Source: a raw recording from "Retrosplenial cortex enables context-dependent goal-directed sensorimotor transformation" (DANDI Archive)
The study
Thirsty head-fixed mice learn to lick for water within 1 s of a brief single-whisker deflection, rewarded in only one of two alternating background noises. Licking after a tone is always rewarded. The study asks how context changes the flow of cortical activity from sensation to movement.

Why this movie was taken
It is one of many sessions imaging left dorsal cortex through cleared skull, not chosen for its content. Awake mouse RD049; GCaMP6f in layer 2/3 excitatory neurons (line inferred), brighter with more population calcium. One dF/F panel, minus each pixel's 25th percentile; -1.9% black, +6.2% white. Anterior right, lateral up, midline along bottom; top right corner is outside the brain and can flicker. Approximate atlas positions (x, y %): whisker S1 (36,42), whisker S2 (34,26), tongue/jaw M1 (74,52), whisker M1/M2 (70,81), retrosplenial (43,90). 200 frames, 0-29.85 s, 15 raw frames averaged each (0.15 s). Pink noise (whisker rewarded): whisker 2.9 s, lick ~3.5 s, water; no-stimulus trials 11.0 and 20.1 s, no lick; whisker 28.3 s, lick ~29.3 s, water. Other movements unlisted. No haemodynamic, motion or bleaching correction; blood volume alters brightness; single cells unresolved.

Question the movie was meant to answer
Does brightness across dorsal cortex change around whisker, no-stimulus and licking events, where and when?

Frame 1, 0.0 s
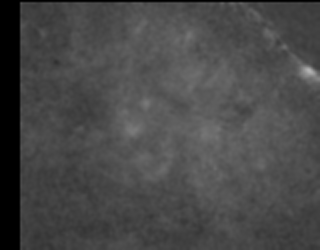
The dorsal cortex of this awake mouse is a sheet of linked sensory and motor areas, and here it sits in a quiet state between events. GCaMP6f in layer 2/3 excitatory neurons binds the calcium that enters as they spike, so each pixel sums the cell bodies and neuropil of many neurons, with slow blood-volume changes mixed in. In other work, a whisker deflection travels through brainstem and thalamus to whisker S1, which excites whisker S2 and whisker motor cortex; tongue/jaw motor cortex helps drive licking. The experiment asks how far this sensory signal spreads toward movement when pink noise makes the whisker worth a lick, compared with trials without a stimulus.

At 0 s, nearly 3 s before the first deflection, most of the cortex is close to its low baseline. Small, faint patches stand slightly above it in and around whisker S1 and the neighbouring somatosensory cortex, while the medial strip including retrosplenial cortex is a little dimmer. The patches probably reflect spontaneous activity or small whisker and body movements, though one frame cannot exclude uneven blood volume. Tongue/jaw motor cortex shows no distinct focus, consistent with no licking at this moment. The brightest spot lies on the brain's edge, so I would not read it as neuronal activity.

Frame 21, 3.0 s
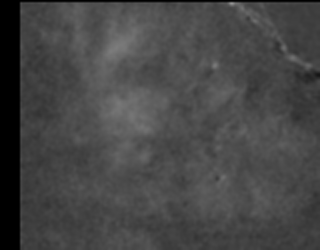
Spontaneous activity moves through somatosensory cortex before the stimulus, so the whisker signal arrives in a network that is already active. Limb/trunk somatosensory cortex, medial and anterior to whisker S1, brightens at 0.3-0.5 s, and whisker S1 itself forms a weak patch at 0.9-1.2 s. At 1.5 s weaker patches appear in anterior lateral cortex and near tongue/jaw M1. A much larger event at 2.0-2.1 s is centred on limb cortex, with a second patch in posterior lateral cortex; whisker S1 lies at its edge and rises far less. It is largely gone by 2.5 s. That rapid rise and fall suits population calcium better than slow blood volume; unlisted movements probably drive part of it.

At 3.0 s, about 0.1 s after the deflection, whisker S1 jumps about 1.6% from its low level, together with a patch just lateral to whisker S2's approximate position, while limb cortex hardly changes. Place, timing and focus fit an early sensory response. In another session of this mouse, a deflection that led to no lick raised whisker S1 and S2 by a similar amount, which supports an evoked signal. Tongue/jaw and whisker motor cortex show no clear focus yet.

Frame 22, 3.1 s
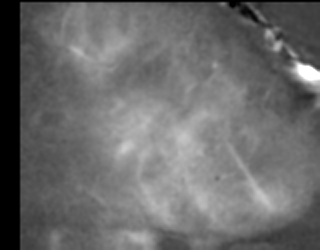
Activity now engages much of the dorsal cortex at once, one step after whisker S1 and S2 responded. In a single 0.15 s step, before the lick at ~3.5 s, broad brightening covers medial somatosensory and limb cortex, frontal cortex around and anterior to whisker M1/M2, posterior lateral cortex and a patch near retrosplenial cortex. Whisker S1 brightens too, but the strongest patches lie medial and anterior to it. Tongue/jaw M1 rises without a distinct focus, and posterior medial cortex changes less.

Whisker S1 exciting frontal cortex takes tens of milliseconds in other work, so spread from the deflection is plausible, but at this sampling the order among the later areas is lost. Such breadth probably also reflects whisking, body movement or lick preparation. The typical rise, about 1.4% in one step, is faster than any in a calcium-insensitive GFP recording from another mouse, so calcium probably contributes. However, that GFP cortex also brightens by over 1% around a lick, so part of the breadth may be optical. Bright lines running toward the midline have no dark partner; they are probably veins losing blood, as draining veins do when mice start to move (PMC11931294). The paired bright and dark brain edge separately indicates a shift.

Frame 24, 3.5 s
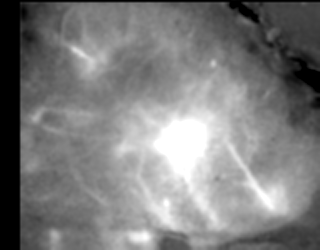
Limb sensorimotor cortex now becomes the dominant active site as the mouse reaches its first lick. A compact focus, probably forelimb cortex from its place anterior and medial to whisker S1 and posterior to tongue/jaw M1, lights up and passes the display ceiling by 3.3 s. By 3.5 s it has grown medially and posteriorly, and the ceiling hides its peak. The onset precedes the reported lick (~3.5 s), so lick feedback alone is unlikely to have started it. Paw or postural movement with lick preparation is my best guess, but no movement record shows this.

Whisker S1 has already levelled off, peaking at 3.3 s and slipping slightly by 3.5 s, while tongue/jaw M1 is still climbing but forms no focus of its own. Medial frontal cortex, including the region anterior to whisker M1/M2, also strengthens, though the bright streaks there follow vessels and probably reflect veins losing blood. Such compact growth within 0.3 s suits calcium from many recruited neurons better than blood volume. A single rewarded trial cannot separate the whisker signal from movement.

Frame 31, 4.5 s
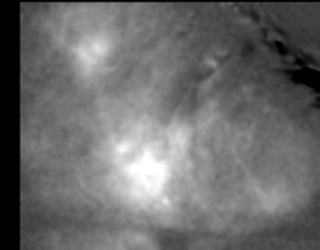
Limb cortex hands its strongest activity from the probable forelimb focus to a more medial, posterior site, probably hindlimb or trunk cortex. As the forelimb focus shrinks from 3.6 s, the second site brightens by 3.8-3.9 s, dims at 4.2 s and surges past the display ceiling at 4.5 s. These separate pulses suggest successive population bursts, probably from paw and postural movements during licking, rather than one spreading wave or slow blood volume.

Tongue/jaw M1 and the face cortex just lateral to it peak at about 3.75 s, some 0.25 s after the lick, then fade by 4.2 s. Mouth sensation or jaw movement could drive this brief peak, though face cortex also brightens after a lick in a calcium-insensitive GFP recording, so part may be optical. Whisker S1 falls by more than half from 3.3 to 3.9 s, then recovers fully by 4.4 s, which suits a sensory response ending and renewed whisking or reward-related activity. Medial frontal cortex falls as the vessel streaks fade, so veins refilling may explain part of that decline. Posterior lateral cortex, possibly auditory, forms a broad patch by 4.5 s; reward-related sound is one possible cause.

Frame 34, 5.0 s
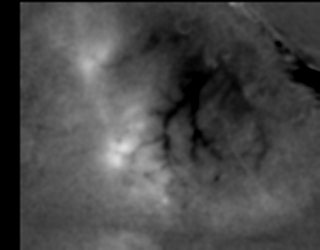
The blood supply now responds to the burst of activity: a branching pial artery tree between whisker S1 and tongue/jaw M1 probably dilates. Its lateral trunk is faintly dark at 4.7 s, the branches running medially stand out by 4.8 s, and both trunk and branches deepen by 5.0 s. More haemoglobin absorbs more light, so the vessels darken. The layout fits middle cerebral artery branches, and the delay of about 1.5 s after the 3.1-3.5 s activity fits neurovascular coupling in other work, where active neurons and neighbouring cells signal arterioles to relax. The darkening lacks paired bright edges, so brain shift is a poor explanation.

The limb cortex burst meanwhile subsides. Its probable hindlimb/trunk focus splits at 4.7 s, and the strongest remaining activity lies slightly more posterior and lateral; the posterior lateral patch also fades. Rising blood volume probably exaggerates these declines, so the dim cortex around the arteries need not contain silenced neurons.

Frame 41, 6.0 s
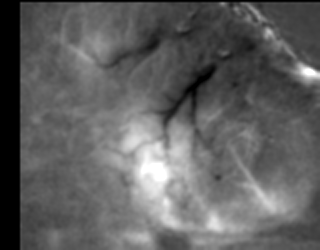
Blood and neuronal signals now separate in time. From 5.0 to 5.3 s the darkening spreads from the arterial tree into the tissue around it, and a second artery branch lateral to whisker S1 sharpens, supporting dilation that fills smaller vessels with more haemoglobin. Falling calcium after the earlier burst probably adds to this low point. By 5.7-6.0 s the tissue has brightened again while the main trunks stay dark, so the recovery probably combines easing blood volume with renewed activity.

That activity is clearest in limb cortex: a compact focus, anterior and medial to the one fading at 5.0 s and probably in hindlimb/trunk cortex, emerges at 5.4 s and exceeds the display ceiling by 5.8-6.0 s. Tissue between the artery branches, probably forelimb cortex, joins by 6.0 s. No stimulus is listed here, so continued licking or a postural movement is the likeliest driver; whisker S1 and tongue/jaw M1 form no comparable focus. Medial frontal cortex also brightens, but its sharp streaks lie along probable veins and stay bright even though the brain edge has turned from dark to bright. The edge reports renewed brain shift; the streaks more likely report veins losing blood.

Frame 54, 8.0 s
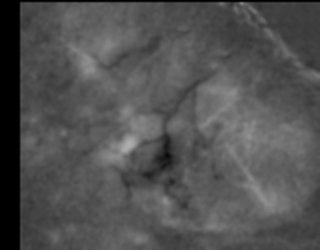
Blood volume now dominates where neuronal activity was strongest. The probable hindlimb/trunk focus last holds a large area above the display ceiling at 6.5 s and fades to 6.9 s. Limb cortex then bursts again at 7.0-7.2 s, including a site just medial to whisker S1, and briefly touches the ceiling before fading by 7.5 s. By 8.0 s the hindlimb/trunk site is darker than its surroundings, centred on the distal artery branches, while the proximal trunk is paler than at 6.0 s. This pattern probably reflects local dilation and blood filling about 1-2 s after these bursts, as the earlier upstream response eases. Falling calcium adds to the dip, so the darkness does not show inhibition.

A small patch just posterior and lateral to this site remains bright, so activity there probably outlasts its neighbours. Fine vessels in lateral cortex gain relief-like bright and dark edges at 6.6-7.4 s and lose them by 8.0 s, along with the bright brain edge. The brain was probably displaced by a movement that then ended, which would also fit the loss of limb activity. Cortex around tongue/jaw M1 stays diffuse, without a clear licking signal.

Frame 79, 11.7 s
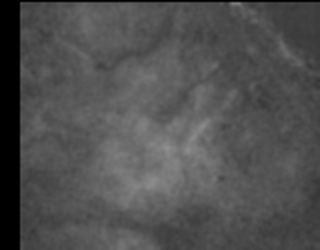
Blood volume peaks and then clears from limb cortex. The darkness is deepest and widest at 8.1 s, then the sharp arterial branches blur into a rounded patch of surrounding tissue by 8.6 s, as expected if small vessels stay filled after the feeding branches ease. It shrinks from 9.0 s and is faint by 10.5 s, about 4-5 s after the burst near 6 s, so the dip probably was mostly vascular rather than lasting neuronal silence.

Frontal and lateral cortex, including tongue/jaw M1, brightens broadly to about 9.2 s, and a weaker patch anterior to whisker S1 follows at 9.9 s before both fade. Frontal population activity, perhaps with unlisted movement, probably contributes alongside clearing blood.

At 11.1 s, just after the no-stimulus trial begins, no widespread activation like that at 3.1 s appears. At 11.25 s, however, probable hindlimb cortex brightens by about 1.4% in one step, and by 11.5 s the activity extends forward to probable forelimb cortex. It is already fading at 11.7 s. Such speed suits calcium, probably from spontaneous activity or a small movement. Tongue/jaw M1 stays dim, consistent with no lick.

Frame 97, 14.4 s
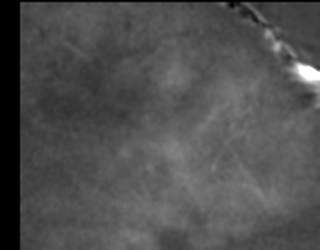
Somatosensory cortex settles into weak spontaneous activity after the no-stimulus trial, with different neuronal groups becoming active in turn. The diffuse limb activity of 11.7 s is gone by 12.2 s, when a small patch in whisker S1 is brighter although no deflection is listed. By 12.6 s the brighter patches lie farther anterior, and at 13.1 s a broader one spans whisker S1, cortex medial and anterior to it and probable forelimb cortex. It fades by 13.5 s, and by 14.0 s whisker S1 and its medial neighbours are dim. The changing locations and sub-second lifetimes suit population calcium better than blood volume, though small unlisted movements may contribute.

The artery branches lose contrast over these seconds, so the vascular response is probably still easing. Frontal cortex near whisker M1/M2 stays slightly raised, and tongue/jaw M1 forms no strong focus, consistent with no lick. At 14.4 s only weak medial limb activity returns; the flare at the brain's edge is not neuronal, and nothing resembles the 3.1-3.5 s response.

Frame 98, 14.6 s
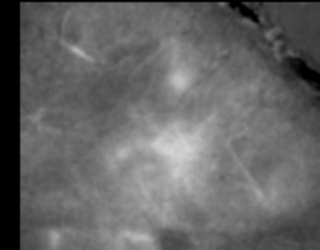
Limb cortex bursts into activity without any listed stimulus or lick, 3.6 s after the no-stimulus trial began. Within 0.15 s the weak medial limb activity of 14.4 s grows into a strong patch across probable forelimb and hindlimb cortex. A smaller patch just medial to whisker S1 joins it, as does a compact focus anterior and lateral to whisker S1, probably mouth or face somatosensory cortex. These sites were already faintly raised at 14.4 s, so recruitment of more neurons there is likelier than blood volume at this speed.

A body or face movement is the probable driver: the brain edge flips from bright to dark, indicating that the brain shifted, and the bright lines along the medial vessels return, probably because veins lose blood. Both make the thin streaks and midline patches unreliable as neuronal signals. Whisker S1 itself and tongue/jaw M1 rise only modestly and diffusely. Because broad activation resembling 3.1 s occurs here without a deflection, much of that earlier breadth may also have reflected movement.

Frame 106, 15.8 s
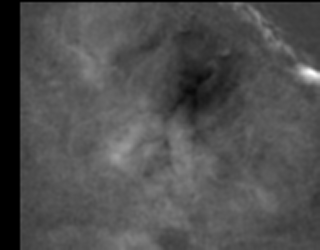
The limb and face burst ends within about a second, and a second vascular response follows it. Probable forelimb and hindlimb cortex and the mouth/face focus peak near 14.7 s. The face focus spreads and weakens by 15.0 s and is gone by 15.3 s, while limb activity fades more slowly. A patch just medial to whisker S1 dims at 15.3 s but rebrightens at 15.6 s, suggesting a separate small burst.

By 15.6 s, a rounded dark area covers cortex at and just anterior to the former face focus. By 15.8 s it is deeper, and dark artery branches run medially between the remaining limb patches. The same arterial tree darkened near 5 s; a delay of about 1 s again fits dilation, with falling calcium contributing. Brain shift explains the edge flip but not this rounded dip. No lick or water is listed here, so this response probably needs neither; movement or arousal may suffice. Tongue/jaw M1 dims without a focus.

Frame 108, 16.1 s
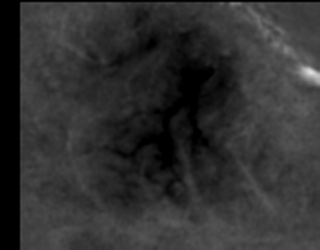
The second vascular response now overtakes the neuronal signal across limb and face cortex. The last bright patches in limb cortex and medial to whisker S1 fade sharply by 15.9 s and are gone by 16.1 s, as calcium from the burst probably falls. Over the same 0.3 s, the arterial darkening extends from the trunk into finer medial and posterior branches, until trunk and main branches drop below the display floor, hiding their true depth. A second artery lateral to whisker S1 also darkens. This apparent trunk-to-branch order may be partly unmasking, because active tissue around the distal branches had been brighter.

The branching pattern, with the brain edge nearly steady, favours arterial dilation over brain shift. Paler lines beside the dark branches and in frontal cortex are probably veins, which in other work dilate less and later. Tissue around the arteries dims too, probably from filling small vessels plus falling calcium, so it does not show neuronal silencing. Tongue/jaw M1 dims less and has no focus.

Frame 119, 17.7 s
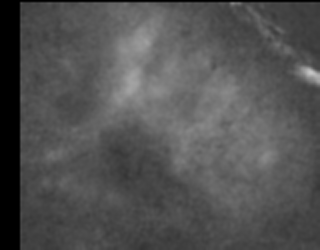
Filling of small vessels deepens the dip in limb cortex before spontaneous activity and clearing blood reverse it. From 16.1 to 16.8 s the darkness spreads from separate artery branches into one tissue-wide patch below the display floor, while the lateral trunk becomes less distinct. Recovery is then fast: the trunk has little contrast left by 17.4 s, and by 17.7 s only cortex medial to whisker S1, probably hindlimb/trunk, stays dim.

Local activity joins this recovery. Patches appear just anterior to whisker S1 by 17.0 s and in medial frontal cortex at 17.1 s. By 17.4 s the strongest patches lie anterior to whisker S1 and near tongue/jaw M1. At 17.7 s whisker S1 jumps by about 1.7% in one step, as part of a band running into more lateral cortex. These sub-second changes, with a steady brain edge, suit population calcium. With no whisker deflection listed, spontaneous activity or self-generated movement is likely. The speed of the rebound cannot tell blood from calcium: in a calcium-insensitive GFP recording from another mouse, limb cortex also dims by nearly 2% and recovers within about 0.6 s.

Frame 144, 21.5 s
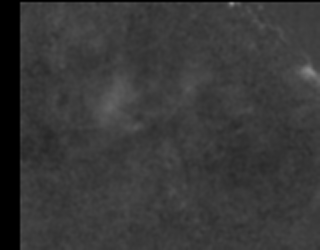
Somatosensory cortex returns to weak spontaneous activity, and the second no-stimulus trial, starting at 20.1 s, evokes no widespread response. The broad rise at 17.7 s falls first in frontal cortex. By 18.3 s a fainter band runs from lateral cortex to probable hindlimb/trunk cortex, filling in the last dark patch, and by 18.9 s it has largely gone. Limb cortex then dims again, but without clear artery branches, so falling calcium, perhaps with diffuse blood volume, is a better guess than another large arterial dilation.

Small neuronal groups then take turns. Two foci anterior to whisker S1, probably in face somatosensory cortex, appear at 19.5 s. Weak activity in probable forelimb cortex follows at 20.3 s, then in posterior lateral cortex at 20.4-20.6 s and posterior to whisker S1 at 20.9 s. At 21.15 s a burst fills whisker S1 and the cortex posterior to it, contracts to whisker S1 at 21.3 s and is fading by 21.5 s. No deflection is listed; self-generated whisking is possible. Its size in whisker S1, nearly 2%, matches the first step after the 2.9 s deflection, so whisker S1 brightness alone cannot identify a stimulus response. Tongue/jaw M1 stays low, consistent with no lick.

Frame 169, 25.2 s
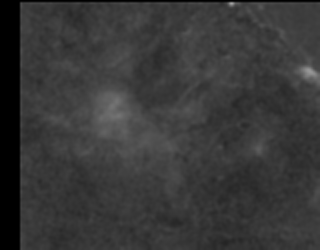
Spontaneous activity keeps passing between areas, and whisker S1 becomes active again about 3 s before the next listed deflection. Its weak patch of 21.5 s is gone by 22.1 s. By 22.6 s a broad patch occupies cortex posterior to whisker S1, probably visual, with weaker brightening in frontal and posterior medial cortex. At 23.4 s the posterior patch persists, while foci stand out anterior to whisker S1, probably in face or forelimb cortex, and just medial to tongue/jaw M1. By 24.0 s the clearest patch is in probable hindlimb/trunk cortex.

At 24.6 s much of the cortex dims, most deeply anterior and lateral to whisker S1; without clear artery branches, blood filling and falling calcium cannot be separated. A compact patch then forms in whisker S1 by 25.2 s, trailing weakly toward limb cortex, with a tiny focus near tongue/jaw M1. Self-generated whisking or internal activity could drive it, so whisker S1's baseline before the 28.3 s stimulus is not silent.

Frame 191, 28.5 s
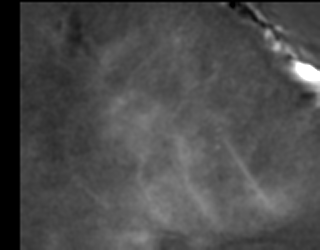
Whisker S1 and medial frontal cortex brighten about 0.2 s after the 28.3 s deflection, but a limb cortex burst came first. The whisker S1 patch fades by 25.8 s and only a small remnant appears at 26.3 s, while cortex just posterior to it, probably visual, dips and a small posterior lateral focus, possibly auditory, lights up. Activity passes to posterior medial and retrosplenial cortex by 26.9 s. At 27.6 s, before the stimulus, probable forelimb cortex bursts in one step, and by 27.9 s the activity has moved into two foci in probable hindlimb/trunk cortex, probably with a postural movement. Limb cortex therefore makes a forelimb-to-hindlimb/trunk sequence without any listed stimulus or lick.

By 28.4 s that burst is gone and whisker S1 starts to rise, before limb cortex does. By 28.5 s whisker S1 and its medial border are moderately bright, and a patch lies in medial frontal cortex, at and anterior to whisker M1/M2. The early rise in whisker S1 fits a sensory response, as at 3.0 s. The frontal patch, about 0.8 s before the lick, could be sensory spread, but it lies along bright vessel streaks, probably veins, and the sharply altered brain edge shows brain shift, so movement is an equally good explanation. Tongue/jaw M1 shows no focus.

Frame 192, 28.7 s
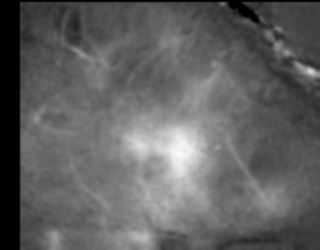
Limb sensorimotor cortex bursts about 0.4 s after the deflection and 0.6 s before the reported lick. In one 0.15 s step, a strong focus appears in probable forelimb cortex and extends medially toward hindlimb cortex, nearly reaching the display ceiling. A weaker focus just medial to whisker S1 joins it, while whisker S1 itself rises only modestly. The speed and compactness suit calcium from many newly recruited neurons better than blood volume.

On the first rewarded trial, the limb focus also appeared 0.3-0.4 s after the deflection, but only about 0.2 s before the lick. Two trials could suggest that the burst follows the whisker, perhaps through a startle-like or preparatory paw movement. However, limb cortex burst unprompted at 14.6 and 27.6 s. In another session of this mouse, under the other noise, neither of two deflections raised limb cortex this way, although a lick followed one of them. A movement that sometimes accompanies the response is therefore the better guess.

Medial frontal cortex stays raised with little further growth around whisker M1/M2, and tongue/jaw M1 shows no focus. Much of the cortex brightens diffusely, and the changing brain edge indicates continuing brain shift.

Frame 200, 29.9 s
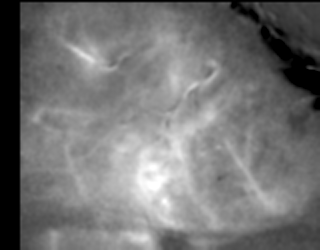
Limb cortex repeats the sequence of the first rewarded trial, passing its strongest activity from probable forelimb to hindlimb/trunk cortex around the lick. The forelimb focus exceeds the display ceiling at 28.8 s, then shrinks into an oblique band reaching toward face cortex by 29.1 s, before the reported lick (~29.3 s). A hindlimb/trunk focus builds by 29.7 s and is strongest at 29.9 s, probably with paw or postural movement during licking.

Between these, tongue/jaw S1, the face cortex lateral to it and tongue/jaw M1 brighten sharply at 29.4-29.6 s, peaking about 0.25 s after the lick, and are fading by 29.7 s. The same delay as on the first trial suggests mouth sensation or jaw movement, though a vessel there shifts and some brightness may be optical.

Whisker S1 falls to near zero at 29.1-29.3 s, then recovers by 29.7 s, as it dipped and recovered around the first lick. An ending sensory response is likely, but blood volume and brain shift are not excluded. Frontal cortex anterior to whisker M1/M2 stands out most at 29.0-29.3 s and then weakens slowly, but vein-like streaks overlap it. The artery's paired bright and dark edges indicate displacement, so dilation is not established before the recording ends.

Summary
Layer 2/3 neurons in this awake mouse's dorsal cortex form linked sensory and motor areas whose calcium signal rises with spiking and is followed by changes in blood volume. Before the first whisker deflection, spontaneous activity already moved through limb cortex (2.0 s). After it, whisker S1 and S2 brightened first (3.0 s), then much of the cortex (3.1 s), then probable forelimb cortex most of all (3.3-3.5 s). Tongue/jaw and face cortex peaked briefly after the lick (3.75 s), and the strongest activity moved to probable hindlimb/trunk cortex (4.5 s), with further bursts near 6 and 7.2 s. An arterial tree darkened at 4.7-5.3 s, probably by dilating, and limb tissue dimmed most at 8.1 s.

Neither no-stimulus trial gave an immediate widespread response, though limb cortex rose modestly at 11.25-11.6 s. Limb and face cortex burst unprompted at 14.6 s, followed by arterial darkening at 15.6-16.8 s. Spontaneous activity then passed between areas, including whisker S1 at 17.7, 21.2 and 25.2 s, and limb cortex burst again at 27.6 s. The second rewarded trial repeated the main sequence (28.4-29.9 s). Movement probably drove much of the limb activity.

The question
Partly. Brightness clearly changes around both rewarded whisker-lick trials. Whisker S1 rises first, within about 0.2 s (3.0, 28.4-28.5 s), one step before limb cortex. Limb cortex rises most, 0.3-0.4 s after each deflection and before the reported lick (3.3-3.5, 28.7-28.8 s), and stays active through licking (4.5, 29.9 s). Tongue/jaw and face cortex peak about 0.25 s after each first lick (3.75, 29.55 s). The no-stimulus trials show only weaker, local changes (11.25-11.6, 20.3-20.6 s).

Another session of this mouse, in which a deflection without a lick evoked a similar whisker S1/S2 rise, supports a sensory origin for that first step. Whisker signal and movement cannot be separated later: limb bursts arise unprompted (14.6, 27.6 s), and a calcium-insensitive GFP recording also brightens by over 1% around a lick. With 0.15 s sampling, two rewarded trials and one context, the order among later areas and any context effect stay unresolved.

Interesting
1. Limb cortex outshines whisker S1, passing activity from probable forelimb to hindlimb/trunk cortex on both rewarded trials and also unprompted at 27.6-27.9 s. This could reflect paw and postural movement that sometimes accompanies the lick. The sequence is fairly certain, its cause is not. Paw and body video, passive whisker trials and registered motion-corrected imaging would test it.

2. The same arterial tree darkens about 1-1.5 s after activity, once with licking and water (5.0 s) and once with neither listed (15.8 s). Dilation by local activity or arousal is likely. The GFP recording dims by a similar amount, so falling calcium is not required, though it may add. Imaging at a haemoglobin-sensitive wavelength, measuring arteriole diameter and tracking pupils would help.

3. Whisker S1 brightens without a listed deflection (17.7, 21.2, 25.2 s) about as strongly as in the first step after the 2.9 s deflection. Self-generated whisking or internal activity could cause this and alter the next sensory response. The brightening is fairly certain, its effect is a guess. Whisker video, and sorting many trials by pre-stimulus S1 activity, would test it.

